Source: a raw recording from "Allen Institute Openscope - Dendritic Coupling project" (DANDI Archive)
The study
Awake, head-fixed mice, free to run on a wheel, watch a screen while two depths of a visual cortical area are imaged at once. The project asks whether coupling between distal apical dendrites and cell bodies depends on how well visual input matches predictions. Mice were habituated to Gabor sequences and natural movies whose patterns were later violated.

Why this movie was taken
It is one of many sessions in the collection, not chosen for what it shows. Male mouse 644972 (Rbp4-Cre;Camk2a-tTA;Ai93, 161 days), lateromedial visual area, GCaMP6f in layer 5 pyramidal neurons (brighter when calcium rises). Left: nominal 29 µm, aimed at apical dendrites. Right: nominal 321 µm, aimed at cell bodies. Contrast is set separately; bright cells can ghost at the same spot in the other panel. Two-photon, 9.5 Hz, motion-corrected and denoised, 3 raw frames averaged per frame; 160 frames, 0 to 50.11 s. Scale not recorded. Natural movies: 'Touch of Evil' reversed 0.8-9.8 s; 'flower' forward then reversed 10.8-19.8 s; 'Touch of Evil' reversed then forward 20.8-29.8 s; 'flower' reversed then forward 30.8-39.8 s; 'worms' reversed then forward 40.8-49.8 s; 1 s blanks between. Recorded running speed is 0 throughout.

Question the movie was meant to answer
How does calcium activity in each plane vary over time, and does it relate to the movies or between planes?

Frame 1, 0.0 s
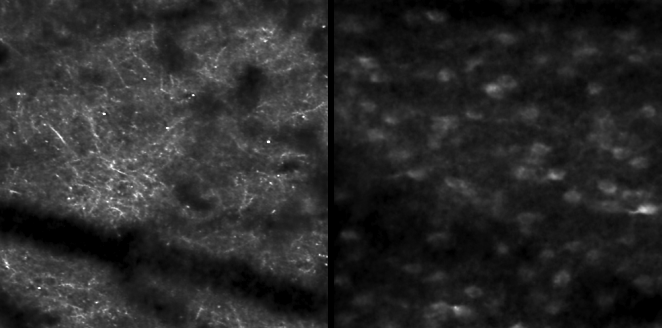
Layer 5 pyramidal neurons in the lateromedial visual area of an awake mouse are being sampled at two levels of one tissue. Their cell bodies sit in the deep plane, and each normally sends an apical dendrite up to branch into a tuft near the surface. From other work, feedforward input arrives largely on basal and perisomatic dendrites, while much feedback reaches the tuft. Tuft calcium spikes can promote burst firing, and back-propagating action potentials can carry somatic activity upward. The experiment asks how tightly these compartments are coupled when films match or violate learned patterns. GCaMP6f reports the calcium that enters with spikes and dendritic events, though its decay over hundreds of milliseconds blurs spike timing.

Now, just before the first film, the deep population looks mostly quiet: dozens of somata are dim, and only a few are bright, including one near the edge of the imaged field with a process attached. The superficial plane holds a dense mesh of fine branches and bright puncta, interrupted by a broad unlabelled band that is probably a surface blood vessel. A single frame cannot separate recent firing from high resting fluorescence or strong expression, so this serves as a baseline, and no tuft can yet be matched to its soma.

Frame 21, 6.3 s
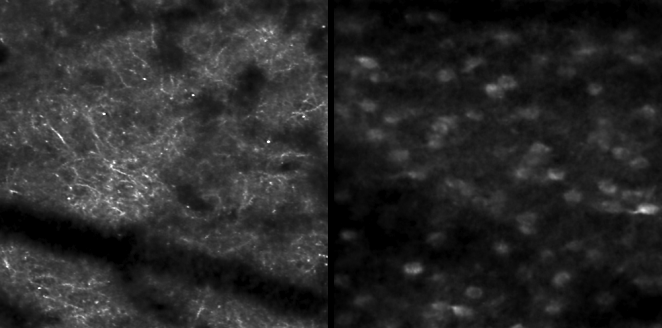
Layer 5 somata fire in a succession of small groups while the reversed 'Touch of Evil' plays, a sparse pattern rather than a population-wide response. Three scattered cells are raised together at 0.9–1.6 s, the first of them already rising before film onset, so it is not purely visually driven. As they fade, three other, widely separated somata brighten together at 2.2–2.5 s, about 1.7 s into the film, and are nearly dark again by 3.2 s. That time course fits a brief shared spike burst followed by calcium clearance and GCaMP6f decay. A single soma then flares near 4.1 s, two more near 5.0 s, one of them beside a cell of the 2.5 s group, and another, in a previously quiet region, now. Successive film content may be recruiting each set, but a single pass cannot exclude spontaneous firing.

The cell with the process stays bright throughout, suggesting high resting signal or sustained firing. The superficial branches stay mostly steady, apart from a brief local brightening near 4.1 s. Its overlap with a somatic event does not establish coupling.

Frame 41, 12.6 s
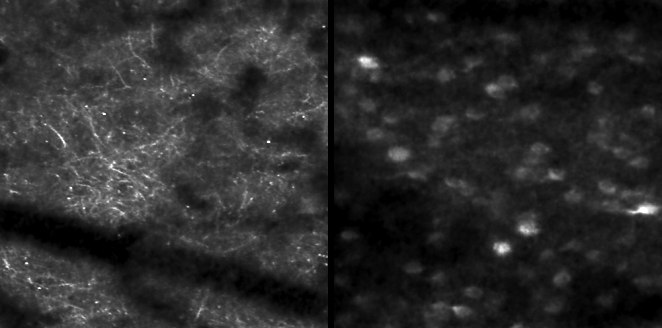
Layer 5 shifts from scattered single-cell activity to its first event in both planes and then to a small co-active group, early in the forward 'flower' film. The soma that flared at 6.3 s is back near baseline by 7.2 s. Another brightens near 8.5 s, and the persistently bright edge cell rises briefly at 8.8 s, before the population falls nearly quiet in the blank. At 11.0–11.3 s, about half a second into 'flower', long tuft branches across the presumed vessel and a short branch elsewhere light together. One distant soma rises with them at 11.3 s and fades as they do, so it could be their parent, though one coincidence cannot show it. Then four others, two of them neighbours, become bright together at 12.6 s.

This group probably reflects short spike bursts in cells sharing input, perhaps excited by the same film content. They appear nearly 2 s after onset, and one belonged to the 2.5 s group, also nearly 2 s into its film, so either content or delay after onset may matter. A spontaneous cortical event remains possible until 'flower' repeats.

The tuft plane shows no matching surge at 12.6 s. A short branch brightens near 8.5 s and has faded by 9.5 s, suggesting a local dendritic event or one cell's back-propagated activity. Tufts of the four active cells may lie outside this thin plane, so somatic-dendritic uncoupling cannot be inferred.

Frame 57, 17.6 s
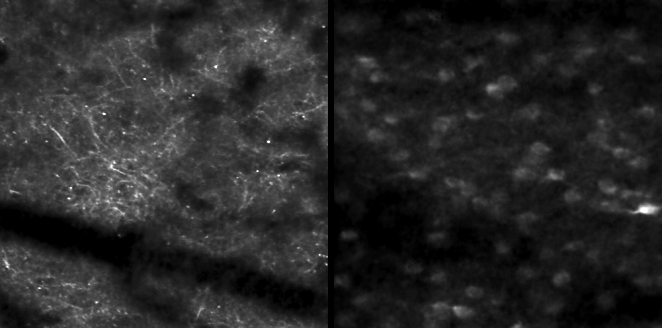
The co-active layer 5 group breaks up within about a second, and then several other cells brighten in overlapping turns. By 13.6 s the somata of the group, including the two neighbours, have dropped close to baseline, as expected after short bursts. One of the four then climbs again from 14.5 s to a higher peak near 15.8 s and fades by 16.7 s, which is too late for GCaMP6f decay and means renewed firing. So the group shared a moment of drive, but not its whole response.

Four other somata brighten modestly in succession between 14.8 and 16.1 s. The persistently bright cell makes the interval's strongest change: it jumps between 15.1 and 15.4 s, peaks at 15.8 s, then declines over about two seconds, so its calcium does vary on top of a high baseline. The slow decline suggests tapering spiking.

If the forward and reversed halves of 'flower' are equal, playback turned at about 15.3 s, close to that jump, but one coincidence cannot show that the turn caused it. The content near the group event should return around 18 s, offering a test of visual drive. A few tuft segments brighten weakly near 15.1 s, with no branch-wide event.

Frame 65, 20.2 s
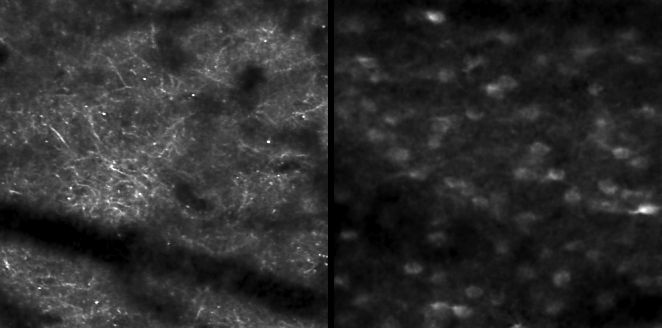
Layer 5 fails the replay test: around 18 s, when the content near the group event should have returned in reverse, no four-cell surge appears. That weakens film content as the shared drive, though reversed motion, adaptation or trial-to-trial variability could also silence cells that do respond to the film.

Instead, two widely separated somata become active on different time courses. One, beside the field edge, begins rising by 18.6 s and is still bright at 20.2 s, probably through repeated spiking. The other climbs to a brief peak at 19.2 s and has largely dimmed by 19.9 s, as expected after a short burst. Two more somata brighten slightly by 20.2 s, in the blank. The edge cell's signal there need not mean blank-period firing, because calcium and GCaMP6f outlast spikes by hundreds of milliseconds.

The tuft plane shows no branch-wide event with either soma, so any matching dendritic calcium is either absent or outside this thin section.

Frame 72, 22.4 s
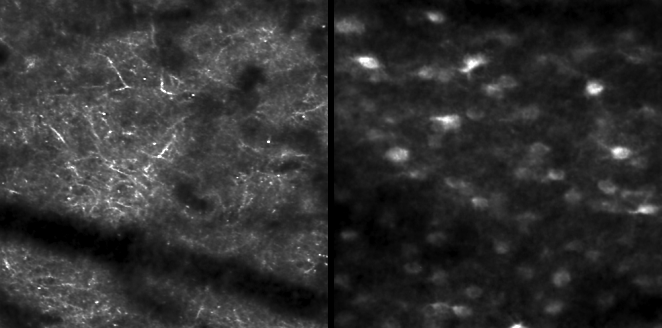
Layer 5 now produces its largest co-active event so far, with many tuft branches active alongside it. One soma is raised by 20.5 s, in the blank, so its activity began before the film. It stays bright through 22.1 s and then fades, probably after repeated spiking. A second, at the field border, is bright by 21.1–21.4 s, and a third rises at 22.1 s. By 22.4 s at least four more, widely spread, brighten almost together, which suggests a shared synaptic volley.

Tuft branches light briefly at 20.5–20.8 and 21.4–21.7 s, then several separate branches brighten at 22.4 s. Their thin shapes and positions do not match the bright somata, so they are not ghosts. Back-propagating spikes or tuft input could explain the match in timing, but no branch can yet be traced to a soma.

The surge comes about 1.6 s into 'Touch of Evil', reversed again, and the order is familiar. All three somata of the 2.5 s group, which fired about 1.7 s into the first pass, are among the cells lighting now, and cells raised at 0.9–1.6 s then were raised shortly before them again. The same neurons returning about 20 s later, the interval between the two film onsets, favours drive by the film. The stronger and wider response this time suggests that internal state also sets the gain.

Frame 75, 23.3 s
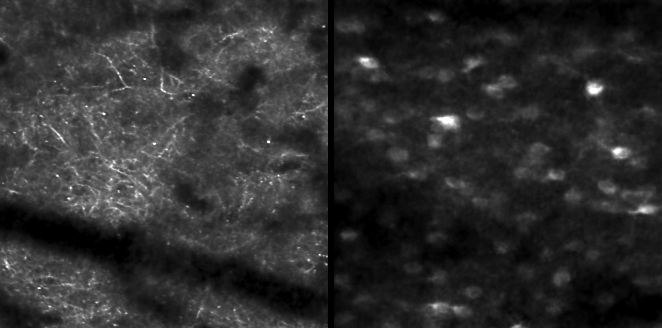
The shared layer 5 volley is breaking up, and each neuron leaves it on its own schedule. Two somata, one near a field corner and one on the opposite side, keep rising to a peak near 22.7 s and then decline. Two others, including one with visible proximal processes, have largely faded by 23.3 s, as expected if their bursts ended around 22.4–22.7 s. Two more, far apart, are still bright at 23.3 s, probably because they kept spiking. Two weaker cells begin to brighten as the others fade, one just beside a still-active soma. As in 'flower', the neurons share a moment of drive but not its duration.

The tuft branches that lit with the event hold through 22.7 s and dim by 23.0–23.3 s, alongside the earlier-fading somata. That fits back-propagated spikes, though shared input to both compartments would look the same. A different, thin branch brightens at 23.3 s, so dendritic activity is also staggered, and its parent soma remains unknown.

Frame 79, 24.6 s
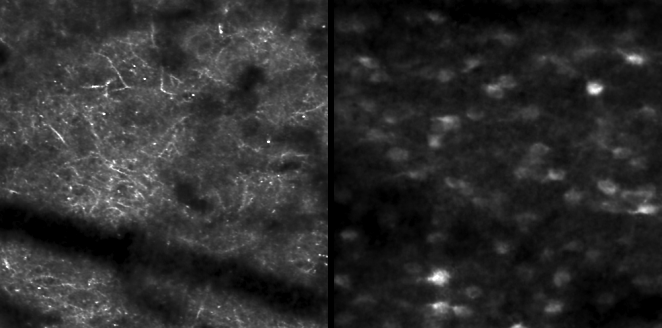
Layer 5 activity continues as a relay of short bursts, and a clear dendritic event appears in the tuft plane. At 23.6 s two separate superficial branches, both already lit at 22.4–22.7 s, brighten sharply together again, then fade over 24.0–24.3 s while most of the mesh stays steady. Such repeated synchrony suggests they belong to one neuron's tuft, lit by a back-propagated burst or a tuft calcium spike, though two cells sharing input would look alike.

Three somata flare around the same time: one beside a fading soma from the volley, one near the field border and one at its edge. The soma that outlasted the volley is a better candidate for the branches' parent, because it was bright at their first event and reaches its highest calcium at 23.6–24.0 s. It stays bright until 24.6 s, probably through sustained firing.

By 24.3–24.6 s a different soma rises steeply, joined by others elsewhere at 24.6 s. Two other tuft segments now light, one running up to an earlier branch that has dimmed, so neighbouring dendrites can be active at different times.

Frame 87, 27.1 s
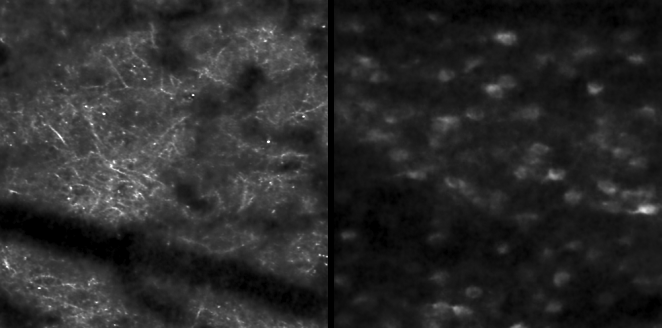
Layer 5 firing passes through another overlapping set of neurons and then subsides. At 24.9 s, somata far from each other flare as the 24.6 s burst cell fades. A third peaks near 25.2–25.5 s, and another climbs steeply to 26.2 s but is nearly back to baseline by 26.8 s, as expected after short bursts. The soma that outlasted the 22.4 s volley dips by 25.2 s, then surges again at 25.8 s, showing renewed spiking rather than slow decay. By 27.1 s most have faded, and only one previously dim soma brightens.

The tuft plane stays active until about 26.2 s. Branches across the presumed vessel light strongly at 24.9 s and are gone by 25.5 s, a dendritic event about as brief as the somatic bursts. The two branches that lit at 22.7 and 23.6 s then brighten a third time at 25.5–25.8 s, just as the persistent soma rebounds. Three matching rises make that soma a plausible parent, though a second neuron sharing its input cannot be excluded.

If the halves are equal, playback turned near 25.3 s. No surge marks that turn, and the 22.4 s content should return near 28.2 s.

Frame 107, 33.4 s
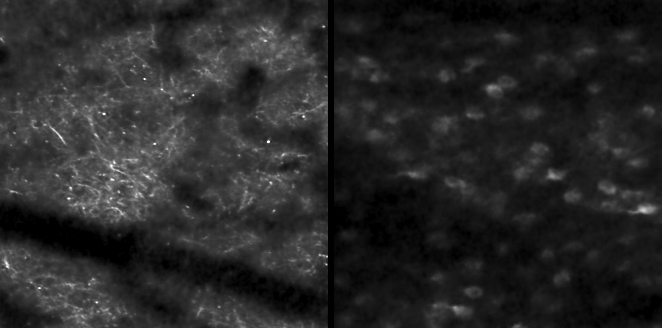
Layer 5 settles from the relay of bursts into its quietest stretch since the volley, with only a few cells clearly active. The soma bright at 27.1 s is dim by 28.0 s, while another rises, peaks near 29.0 s and returns close to baseline by about 30.6 s. That is too slow for one GCaMP6f decay and suggests tapering spiking. A nearby soma rises more weakly, peaking around 29.3 s. One more brightens slightly at 31.2 s, just after 'flower' begins, too little to show a film-onset response.

No volley is evident at any point from 28.0 to 29.3 s, across the expected return of the 22.4 s content with motion now forward. The cells recruited by the reversed 'Touch of Evil' therefore do not respond to its imagery alone; direction of motion, the preceding sequence or adaptation must also matter if the film drives them. The tuft plane also calms, with only a weak, brief brightening of a few short segments near 29.6 s, so both compartments quieten together, perhaps through lower shared drive.

'Flower' has begun in reverse without raising a group. If the reversed film starts from its end, its opening shows content not seen in the first half of the earlier forward presentation, so this is not a repeat of the 12.6 s moment.

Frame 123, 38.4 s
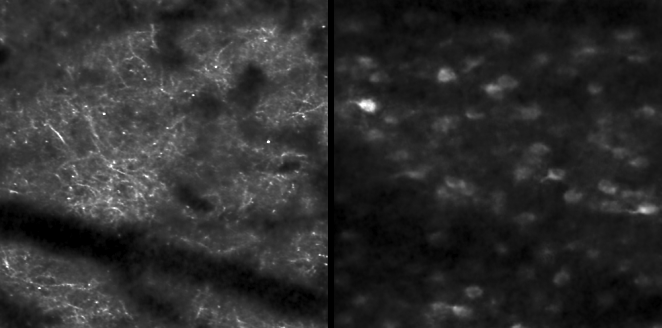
Layer 5 stays sparse through most of the reversed-then-forward 'flower', then begins to rebuild. Two well-separated somata, each with a visible process, flare together at 34.4 s and are mostly back to baseline by 35.0 s, as expected after short bursts. A third, at the field edge, rises modestly at 35.9 s and fades. The population is almost quiet at 36.9 and 37.5 s.

The 12.6 s group has not reassembled anywhere in this presentation. How far this weakens film drive depends on playback: if the reversed half starts from the film's end and then retraces it, the content near 12.6 s is not shown here at all. The absence of that group near 18 s, in the earlier retrace, remains the fairer test, and there motion was reversed.

By 38.4 s one previously dim soma is intensely bright with its proximal process, probably from a strong burst, while another brightens moderately and a third weakly. A few thin tuft branches, including one across the presumed vessel, also look brighter then. That is compatible with back-propagation or shared input, but none can be assigned to these somata.

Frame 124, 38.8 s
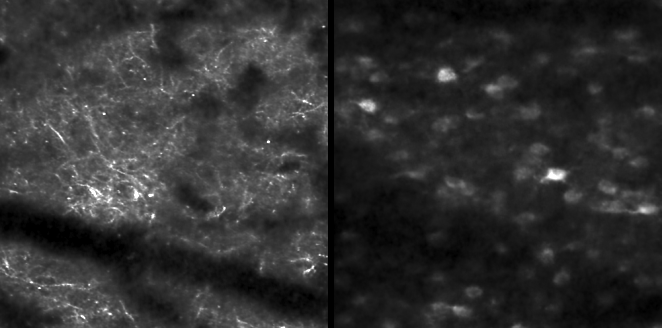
Layer 5 activity hands over from one neuron to the next within a third of a second, and the tuft plane joins in with its most extensive event so far. The soma that was intensely bright at 38.4 s is already dimming, as expected once a burst ends. The weakly active cell surges to become the brightest in the field, with its proximal processes filled, which fits a strong spike burst. The moderately active soma climbs further, and a fourth, distant cell brightens slightly.

At the same time, dendrites brighten in a dense patch beside the presumed vessel, in a short branch farther along it and in another group across it. None has the shape or position of the surging soma, so ghosting does not explain them. Back-propagated spikes, tuft calcium spikes or shared input to several neurons could, and the patch cannot be assigned to a soma.

If the halves are equal and playback retraces itself, the same content played in reverse near 31.8 s, when both planes were nearly quiet, so imagery alone does not explain the event.

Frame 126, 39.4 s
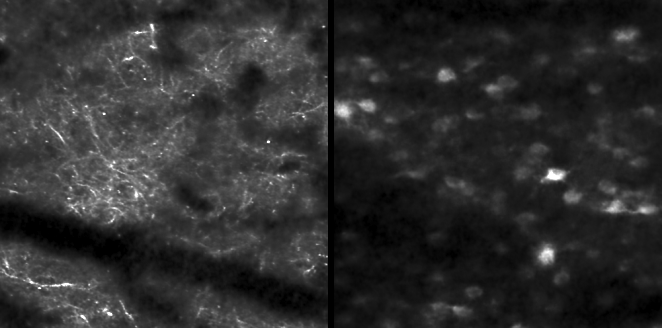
Layer 5 activity builds from a handover into a wide, staggered group event, comparable to the 22.4 s volley, as new neurons join before earlier ones have fallen silent. The soma with filled proximal processes peaks at 39.1 s and begins to dim, while the earlier burst cell holds briefly and then fades. Three others switch on at 39.1 s: one at the field edge, one just beside the persistently bright cell, and the distant cell that was barely active. The edge and distant cells climb further by 39.4 s, when another far-off soma brightens. Such spread suggests a shared rise in network drive.

Tuft activity peaks at 39.1 s and moves between branches. The dense patch beside the presumed vessel fades by 39.4 s, long branches across it flare at 39.1 s and partly decline, and a separate branched segment lights at 39.4 s. The long branches are the ones that lit at 11.3 s, and the distant soma that rose with them then rises with them again. The recurrence makes it a plausible parent, with dendrite and soma joined by back-propagated spikes or a tuft calcium spike. Other tufts are probably active in turn.

If playback retraces itself, the matching reversed content, near 31.2 s, brought no comparable group, so film imagery alone does not explain it.

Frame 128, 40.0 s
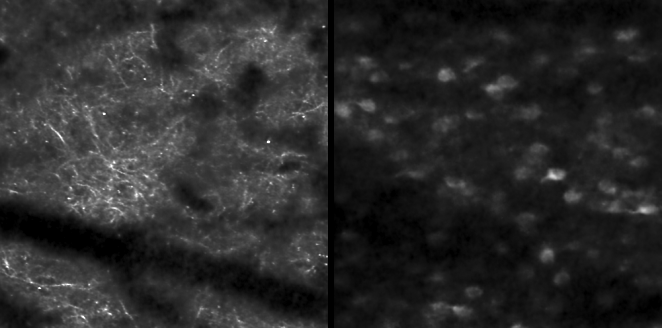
The layer 5 group event is ending, and this time its members decline nearly together, unlike the staggered exit from the 22.4 s volley. By 39.7 s the edge soma, the cell with filled proximal processes, the neuron beside the persistently bright cell and the other strongly active soma are all dimming. By 40.0 s the edge cell and the persistent cell's neighbour have lost most of their signal. This fits spiking that stopped or dropped sharply, followed by calcium clearance. The far-off late joiner peaks at 39.7 s and then falls too, while a soma in a close pair elsewhere brightens modestly at 40.0 s.

In the tufts, the branched segment lit at 39.4 s persists at 39.7 s and is nearly gone at 40.0 s, and branches across the presumed vessel also dim. Both compartments therefore quieten together, probably as shared drive falls.

'Flower' ends at 39.8 s, but several somata were already fading around then, so its offset probably did not start the decline. No offset surge appears.

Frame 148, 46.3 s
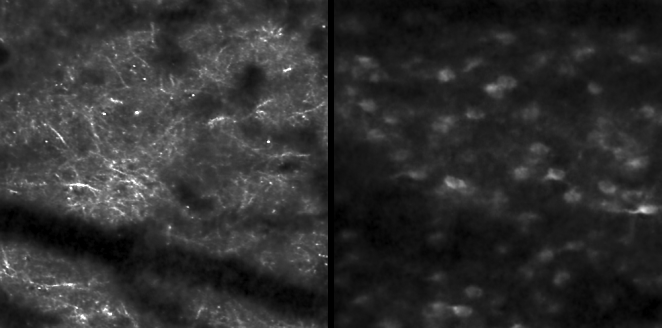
Layer 5 regroups briefly after 'worms' begins, quietens, and then becomes active mainly in the tuft plane. At 41.0 s few cells are raised. By 42.2 s the distant soma of the 'flower' event surges again, another near the field edge rises, and one at the border brightens. The same long branches across the presumed vessel flare with that soma, as they did at 11.3 and 39.1 s, and both have dropped by 43.2 s. Three joint events under different films suggest that this soma and these branches belong to one neuron, and that its two ends are often active together. Shared input to two cells remains possible. The border soma is brighter at 43.2 s, after the branches have dimmed, so it is the weaker candidate. The edge soma fires longer, bright until 44.1 s.

At 46.3 s several scattered tuft segments light with only modest somatic brightening. In primary visual cortex, nearly all tuft transients of layer 5 cells also appear in their proximal compartments (PMC6974354), so tufts of unsampled somata are a likely explanation. Dendritic input that evokes little firing, or a small focus shift exposing new branches, could look similar.

If the halves are equal, playback turned near 45.3 s, and the 42.2 s content should return near 48.4 s.

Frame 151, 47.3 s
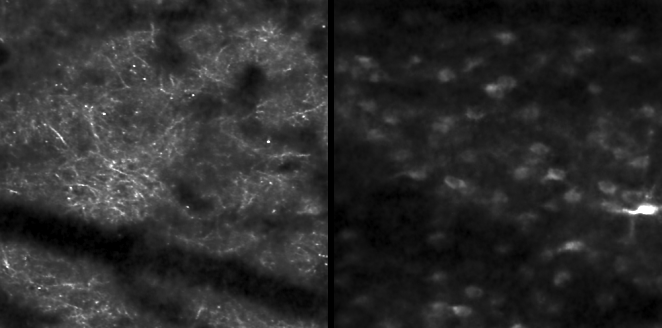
Layer 5 activity now concentrates in one neuron as the tuft event dies away. The persistently bright cell near the field edge climbs gradually through 46.6 and 47.0 s, then surges by 47.3 s, with its main process and finer neurites also brighter. A build-up over about a second suggests repeated or accelerating spiking that loads calcium into the soma and proximal dendrites. A second soma, with its own process, brightens sharply only at 47.3 s, probably at the start of a separate burst.

The scattered tuft segments from 46.3 s mostly last to 46.6 s and are gone by 47.0 s, while the surrounding mesh stays in place. This favours dendritic calcium transients over the focus shift considered earlier. Several modestly raised somata dim over the same period, so weak somatic firing may have accompanied the tuft event.

No clear new tuft event accompanies the edge cell's surge. Its tuft may lie outside the sampled section, so this does not show uncoupling.

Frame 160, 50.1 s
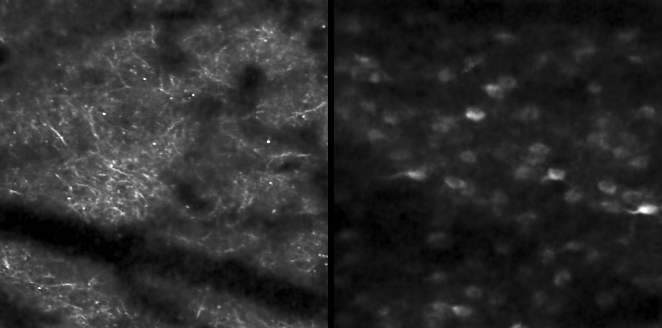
Layer 5 ends the recording with overlapping bursts in a few neurons and one brief tuft event. The edge cell stays intensely bright to about 48.5 s, then declines slowly, probably as prolonged spiking tapers. The other soma active at 47.3 s fades within a second. A central soma surges at 48.2–48.5 s and falls by 49.2 s, as another, already rising, peaks. The central soma is the one that surged with filled processes at 38.8 s. Its calcium is almost as high now, yet the dense tuft patch that lit then stays dark, so that patch is probably not its own tuft, or its somatic bursts do not always invade the tuft.

At 49.2 s separate superficial branches, including a long pair, brighten and largely fade by 49.8 s. They have no matching bright soma directly below, unlike a faint patch at 47.9 s that is probably the edge cell's ghost. Local dendritic input or back-propagated spikes could explain them, but no parent is identifiable.

The 42.2 s content should return near 48.4 s; somata are active then, but the long branches across the presumed vessel show no comparable flare. One soma with a process brightens modestly by 50.1 s, with no surge at film offset. Across the session, the planes often rise together, and the clearest film-timed activity remains the group that recurred in the two reversed openings of 'Touch of Evil'.

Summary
Layer 5 pyramidal neurons receive input on basal dendrites and on superficial apical tufts. Calcium, reported by GCaMP6f, enters with somatic spikes, back-propagated spikes and local dendritic events. For most of the movie, a changing minority of somata fired in probable bursts lasting about a second, alone or in small groups such as those at 2.5 and 12.6 s. Wider, staggered groups formed at 22.4 s and 38.4–39.7 s, when many tuft branches also lit. After 22.4 s, activity passed between cells until about 26 s, then stayed low, apart from brief single-cell and paired bursts, until 38 s. The later group declined more nearly together by 40.0 s. Tuft events were brief and confined to particular branches, as at 11.3, 23.6, 24.9, 39.1 and 42.2 s. At 46.3 s, scattered tuft segments lit with only modest somatic change. A persistently bright soma then surged at 47.3–48.5 s. Both planes were quieter by 50.1 s.

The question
Largely answered for timing, partly for coupling. Film locking is supported for the reversed opening of 'Touch of Evil'. The three somata that fired together at 2.5 s, about 1.7 s into the first pass, fired together again at 22.4–22.7 s, and earlier cells in the sequence also repeated. Somatic activity in the first five seconds of that film matched the later pass best at a lag of about 20 s, the spacing of the film onsets. In the same mouse the next day, several of these cells fired 1.6–1.9 s after another 'Touch of Evil' onset, labelled forward there, and cells active 2.1–2.5 s into reversed 'worms' also fired at that delay. So delay after onset and content are not fully separated. Groups did not return when content was retraced in the other direction (near 18 and 28.2 s), and the 'flower' presentations may not share content. Total activity in the two planes rose and fell together (correlation 0.64), but tuft events also came with little somatic change (46.3 s), and a strong somatic burst at 48.5 s came without one. Two sets of branches repeatedly lit with one soma each, so coupling within single neurons is plausible, not proven.

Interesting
1. Long branches across the vessel lit with one distant soma at 11.3, 39.1 and 42.2 s (correlation 0.92; next-best soma 0.61). Two other branches rose with one soma near 22.7, 23.6 and 25.8 s (0.91). Both pairings recurred in the same mouse the next day, though the exact tuft branches in focus differed. These are probably tuft and soma of single neurons, which would fit the high coupling reported in primary visual cortex (PMC6974354). My confidence is fairly high for the pairing and low for the direction of spread. Tracing the trunk between planes would test it.

2. The 'Touch of Evil' group was stronger and wider on its second pass than on its first, although the opening was the same and recorded running was zero. Internal state, such as arousal, could set this gain. My confidence is high for the repeat and moderate for the gain change. Pupil tracking and many repeats would test it.

3. The group at 38.4–39.7 s had no counterpart when its content played in reverse some seven seconds earlier, so shared internal drive is possible. Abnormal synchrony is a less likely cause: epileptiform events were seen in 0 of 11 mice of this genotype with intact Cre control, but in 4 of 4 with germline recombination (PMC5604087), so this mouse's genotype matters. My confidence is moderate for shared drive and low for its source. Field potentials would separate these.

